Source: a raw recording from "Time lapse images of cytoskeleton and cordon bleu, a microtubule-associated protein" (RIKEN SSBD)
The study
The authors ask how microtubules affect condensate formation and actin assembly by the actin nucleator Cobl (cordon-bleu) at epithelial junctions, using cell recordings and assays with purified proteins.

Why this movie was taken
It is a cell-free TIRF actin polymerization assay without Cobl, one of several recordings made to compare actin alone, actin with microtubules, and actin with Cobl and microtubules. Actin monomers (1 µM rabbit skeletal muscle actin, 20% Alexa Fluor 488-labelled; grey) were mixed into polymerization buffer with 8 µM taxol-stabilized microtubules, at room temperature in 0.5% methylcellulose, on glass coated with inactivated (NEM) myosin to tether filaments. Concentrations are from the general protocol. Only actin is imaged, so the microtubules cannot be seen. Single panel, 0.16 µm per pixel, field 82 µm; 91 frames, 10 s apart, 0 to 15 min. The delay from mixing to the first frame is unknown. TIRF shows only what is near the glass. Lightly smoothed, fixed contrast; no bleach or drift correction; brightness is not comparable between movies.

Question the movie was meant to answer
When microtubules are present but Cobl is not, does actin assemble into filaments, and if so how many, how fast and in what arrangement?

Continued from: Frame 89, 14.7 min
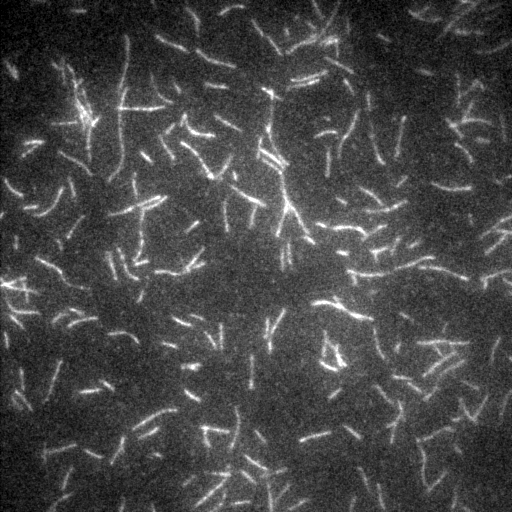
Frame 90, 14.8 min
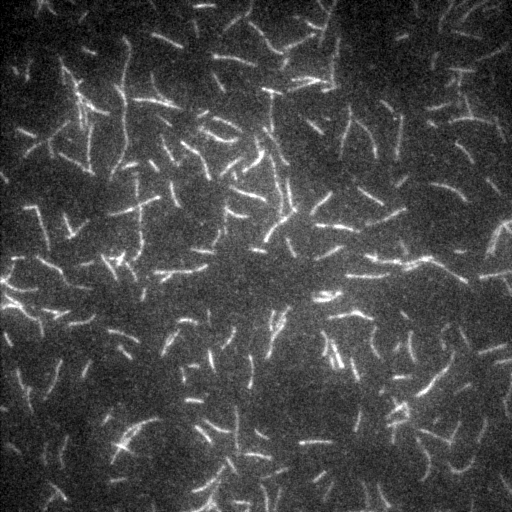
Actin's last good candidate for a stable branch has come apart, so every branch-like junction followed closely so far has proved reversible. The T arm that stayed on the 16 µm filament for over a minute now lies about 1–2 µm from it, and its far end meets another filament instead. Its long contact probably reflected neighbouring NEM-myosin tethers. The 16 µm filament and its 8 µm partner again show a splayed end where they meet, supporting overlap.

The inverted Y on the central filament has also broken up within 10 s. The column above it, which looked nearly continuous, resolves into staggered filaments of about 6, 7 and 10 µm, so it too was composite. The upper-left brush spreads into separate arms while a new bright cluster gathers lower left, which fits weak crowding by methylcellulose.

The S-shaped filament still barely moves. The count is roughly 155–180 with mixed orientations: without Cobl, actin still forms many filaments, but no large lasting bundles or visible microtubule-guided arrays.

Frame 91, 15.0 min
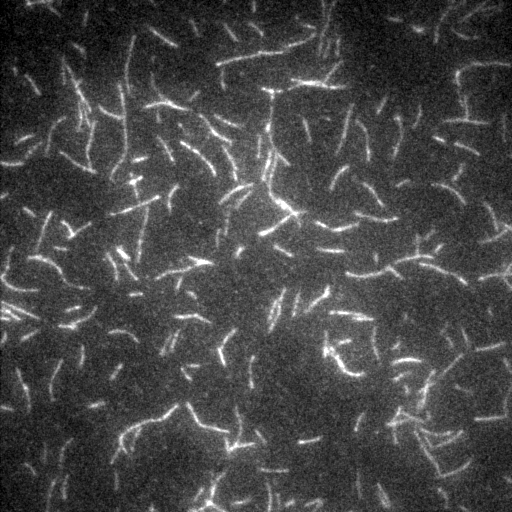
Actin ends the recording as a crowd of separate filaments that keep swapping partners, with total polymer still creeping up over the last minute while filament number holds. The 16 µm filament and its partner, now about 9 µm, lie visibly side by side with facing ends overlapping by roughly 2 µm, so these two have not annealed. The 16 µm piece itself has stayed continuous for about two minutes. At about 0.5 µm per minute it would have needed some 30 minutes to grow, and it has no doubled stretch, so annealing of the three filaments that met there is likely.

Elsewhere, the long chain right of centre loses its outer filament and gains a neighbouring one within 10 s, while two filaments higher up align into a 16 µm line. One short side-by-side pair has stayed together since about 11.8 min, closing and splaying repeatedly. The S-shaped filament barely moves, probably held by NEM-myosin.

So without Cobl, actin assembles slowly into about 155–180 filaments, typically 4–4.5 µm long, nearly randomly oriented and loosely touching. Total filament length has nearly doubled since 11 min, through both more and longer filaments, although the count was steady over the last minute.

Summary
Purified actin must first form unstable seeds, then lengthens by adding monomers to filament ends. Without Cobl, that first step is slow. Only one to a few clear filaments lay at the glass until about 4.5 min; some appeared already several micrometres long, so they probably formed in solution and settled. More than twenty were visible at 6.3 min, about 70 at 8.3 min, 100–110 at 10 min, 120–130 at 11 min and roughly 155–180 at 15 min. Trackable filaments lengthened by about 0.3–0.6 µm per minute, so most early gain came from new arrivals. There was no plateau: total filament length rose almost steadily, by nearly 100 µm per minute in this field from 11 to 15 min, and nearly doubled. Number rose by about a third and typical length from 3.5 to 4.4 µm. Only the count looked steady in the last minute, when overlaps make counting hard.

NEM-myosin probably tethered the longer filaments while short ones exchanged with solution. Methylcellulose crowding probably favoured contacts, producing Ts, Vs, bright bars and chains. Nearly all branch-like contacts followed closely came apart or shifted. One side-by-side pair stayed together from about 11.8 to 15.0 min, but kept opening and closing.

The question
Largely answered for assembly and arrangement. Actin does assemble without Cobl: few filaments before 4.5 min, more than twenty at 6.3 min and roughly 155–180 in the 82 µm field by 15 min. Elongation is slow, about 0.4 µm (2.5 subunits per second) per minute for the best-followed filament. Orientations are close to random, filaments separate or loosely crossing, without large lasting bundles or evident microtubule tracks.

Microtubules alone show no consistent effect. The two actin-alone movies reach about 290 and 370 µm of filament in the field at 10 min and 660 and 900 µm at 15 min. Two microtubule movies, including this one, give about 330–360 and 590–835 µm. A third microtubule replicate lags, but its clock is uncertain. Loose contacts and clusters also form with actin alone. One movie with Cobl and microtubules has about 850 µm by 10 min, more than twice as much. These are threshold-based lengths from few movies with unknown mixing delays, so small effects remain possible. Microtubules are unseen, so their contact with actin cannot be excluded; in other work the two did not bind without a linker [PMC12402178].

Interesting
1. *Unequal growth.* The oldest long filament stayed near 7.5 µm from about 2 to 11 min while a shorter one grew from about 1.8 to 5.5 µm by 10 min. Its barbed end may be blocked, perhaps by the surface or a contaminating capper. Confidence: high for the stall, low for the cause. Test: end-labelled filaments, less NEM-myosin, and added capping protein.

2. *Weak, reversible clustering.* Bright bars formed and scattered within 10–20 s, notably around 13.7–14.0 min. Crowding may create attractions close to thermal energy; in other work 0.5% methylcellulose bundled actin outright, but at 9.5 µM [PMC2443286]. Confidence: high for reversibility, moderate for crowding. Test: vary methylcellulose, actin and salt, with faster imaging.

3. *Probable annealing.* At 12.7–12.8 min filaments of about 7, 5.6 and 2 µm met; by 13.0 min they formed one 16 µm filament that stayed continuous to 15.0 min with no lasting doubled stretch. The persistent short filament jumped from 5.6 to 8.3 µm within 10 s at 10.3 min and stayed extended to the end. Neither fits monomer addition, and annealing is well established with purified actin [PMC9252579]. Confidence: moderate. Test: mix filaments prelabelled in two colours and look for alternating segments that persist after dilution.

